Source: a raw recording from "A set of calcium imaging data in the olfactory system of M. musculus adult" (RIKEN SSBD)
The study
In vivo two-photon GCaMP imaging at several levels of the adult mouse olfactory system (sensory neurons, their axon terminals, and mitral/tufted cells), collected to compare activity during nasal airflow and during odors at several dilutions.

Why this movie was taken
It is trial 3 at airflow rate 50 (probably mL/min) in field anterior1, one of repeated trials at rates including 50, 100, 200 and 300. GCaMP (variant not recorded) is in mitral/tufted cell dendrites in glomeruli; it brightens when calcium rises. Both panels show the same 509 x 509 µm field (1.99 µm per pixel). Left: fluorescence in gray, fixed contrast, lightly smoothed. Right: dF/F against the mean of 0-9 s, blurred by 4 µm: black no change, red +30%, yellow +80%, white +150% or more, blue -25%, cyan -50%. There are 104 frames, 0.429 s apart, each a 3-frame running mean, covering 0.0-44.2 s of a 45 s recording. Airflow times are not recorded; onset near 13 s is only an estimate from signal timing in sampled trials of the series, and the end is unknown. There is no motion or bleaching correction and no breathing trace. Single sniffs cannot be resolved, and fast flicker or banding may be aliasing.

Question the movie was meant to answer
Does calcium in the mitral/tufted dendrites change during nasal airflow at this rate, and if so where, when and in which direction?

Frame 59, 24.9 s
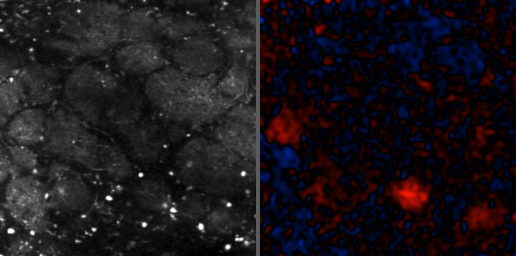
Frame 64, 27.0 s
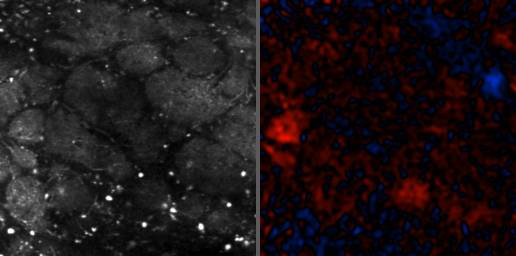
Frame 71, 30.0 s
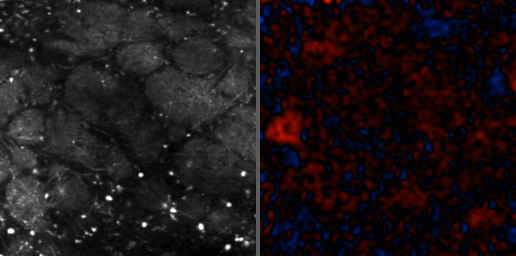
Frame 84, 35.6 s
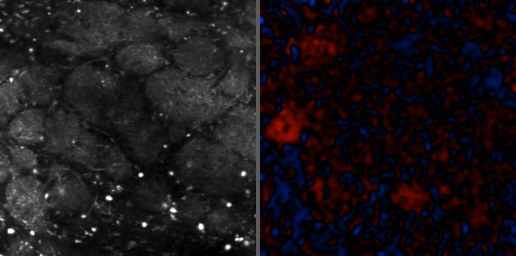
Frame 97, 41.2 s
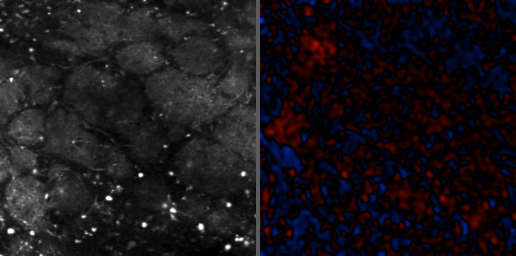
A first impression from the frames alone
A glomerulus nearly silent at onset is raised for almost 20 s late in the trial. Seen: it rises only weakly during the shared excitation, builds from about 24 s to about 20% at 26 s, and stays partly raised until about 43 s inside its own outline. The notes report the same late rise in other trials at this rate, and a larger one at rate 300 starting as the shared response collapses. Established: mitral/tufted cells can show offset and rebound responses to odors. Inference: this may be an offset response to flow without added odor, a release from lateral inhibition, or slow delivery of residual odor or humid air. A duration this long is unusual for simple rebound firing.

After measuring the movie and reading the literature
A glomerulus brightens late, around airflow's apparent end
In one mouse's smell centre, one cluster of nerve-cell branches that barely joins the shared response to moving air brightens about ten seconds later in all six trials checked, around when the air appears to stop, resembling the after-responses already known for odors.

The cause of this event cannot be tested here: every trial has the same apparent timing, none lacks airflow, and sensory axons and breathing were not recorded with it. The event itself is solid.

Most glomeruli in this field light up together when air starts to move through the nose. One at the left edge hardly takes part, then brightens about ten seconds later. In the main movie it rises from +6% at 18-22 s to +26% at 26-28 s and fades until about 43 s. It does so in 6 of 6 movies, inside its own outline, while none of 250 random discs away from known late-active sites comes near it. Motion, duplicated frames and the running average do not explain it. Much of its small early signal is probably light spilling in from bright neighbours, being strongest at the rim and tracking the surround.

When does it start? In 2 of 2 trials at rates 200 and 300 it rises sharply as the shared plateau collapses, at about 24 s. I infer that flow ends just before. At rate 50 there is no plateau, so the end of flow is assumed. An earlier creep passes its control in only 1 of 6 trials.

Is it larger with stronger flow? Both high-rate trials exceed all four low-rate ones, about 50% against 25%, but the raw change is only 1.7-fold, baselines and imaging position differ, and each higher rate has one trial.

Why does it happen? Release from inhibition is the leading account, at about 40%. A lower-right glomerulus is held below baseline in 2 of 2 high-rate trials and then overshoots, and a lower-middle one does something similar at 300. The evidence against is considerable. The target is not clearly below baseline before its rise in any of 6 trials, even after subtracting spill. The lower-middle one barely changes at 200, and several glomeruli suppressed in 4 of 4 low-rate trials show no consistent overshoot. A fixed delay from flow onset, residual odor, and a change in breathing remain open.

The source paper could not be read (searches 11, 15, 33). The nearest known paper I opened, PMC13066794, reports odor OFF responses in mitral/tufted glomeruli that include rebound and last many seconds, so the reader's claim of unusual duration is not supported. What remains new in the print I could search is one glomerulus in one field responding late to airflow without added odor: a reproducible new case of a known kind. The decisive test is to change flow duration while imaging its sensory axons.

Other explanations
Response to flow onset with a fixed delay of about 10 s: about 20%. For: same time in all 6 trials; one duration only. Against: rise locked to plateau collapse in 2 of 2 high-rate trials.
Residual odor or humidity reaching its receptors late: 15-20%. For: selective, slow decay, larger with more flow. Against: does not explain lower-right suppression in flow. Not excluded.
Change in breathing after flow: 10%. For: sniff bursts at odor offset raise M/T signal (PMC3610170). Against: most regions stay near baseline late.
Rebound in sensory neurons after inhibited input: about 10%; no axon data for this glomerulus.
Processing or motion artefact: under 3%. The 3-frame running mean can shift or smear timing by about one frame (0.43 s), so sub-second locking is not claimed; it cannot create a rise lasting many seconds. The dF/F baseline, color scale and blur are not the source, since the gray panel shows it. Single plane: a slow axial shift confined to one glomerulus in 6 of 6 trials is unlikely but not measured.
These causes overlap, so figures need not sum to one.

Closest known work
Nearest: PMC13066794 (passages opened; iScience 2026). Same: two-photon GCaMP of M/T dendrites in glomeruli; odors evoke mostly separate ON and OFF groups, with rebound after suppression and activity lasting many seconds. Differs: 5 s odors in a constant air stream. Left as new: a late response to airflow without added odor, one glomerulus, 6 of 6 trials. It removes the reader's point that the duration is unusual.
PMC3578271 (passages opened): juxtaglomerular OFF cells to odor; three durations proved offset locking. Differs: interneurons, odor.
PMC4219419 (passages opened): mitral cells occasionally show odor off-responses. Differs: cells, odor.
PMC11908152 (passages opened): stronger odor drive gives stronger suppression in subsets of M/T glomeruli. Differs: offset not its topic.
PMC3610170 (passages opened): sniff bursts in clean air and at odor offset raise M/T signal.
PMC6397952 (passages opened): M/T cells preferring concentration decrements. Differs: single-sniff spikes.
PMC3027679 (passages opened): deodorized nasal flow patterns M/T firing in rat. Differs: no late response in the passages read.
Iwata et al. 2017: not opened.

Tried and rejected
Against my reading: no clear suppression of the target before its rise, raw or spill-corrected; other suppressed glomeruli mostly do not overshoot.
Withdrawn from my first draft: that the rise starts 2-3 s early at low rates (beyond its control in 1 of 6 trials; the four-trial low-rate average, 5.5% against a control maximum of 5.2%, is marginal); that it doubles with rate (raw 1.7-fold); that both companions step up at both high rates (one does so clearly only at 300).
Rate is confounded: one trial each at 100, 200 and 300, different baseline brightness, and fields displaced by up to about 3 px with a match to the main movie of 0.89-0.96.
Hinge fits of rise onset spread over 21.1-23.5 s; rate-50 plateau fits are meaningless. Motion, duplicates and spill rejected as the cause of the late rise. The random-disc control failed on a formatting error in a check and was rerun in a check. Ten searches (11-13, 15, 16, 20, 21, 25, 26, 33) returned no paper on M/T offset responses to airflow alone.

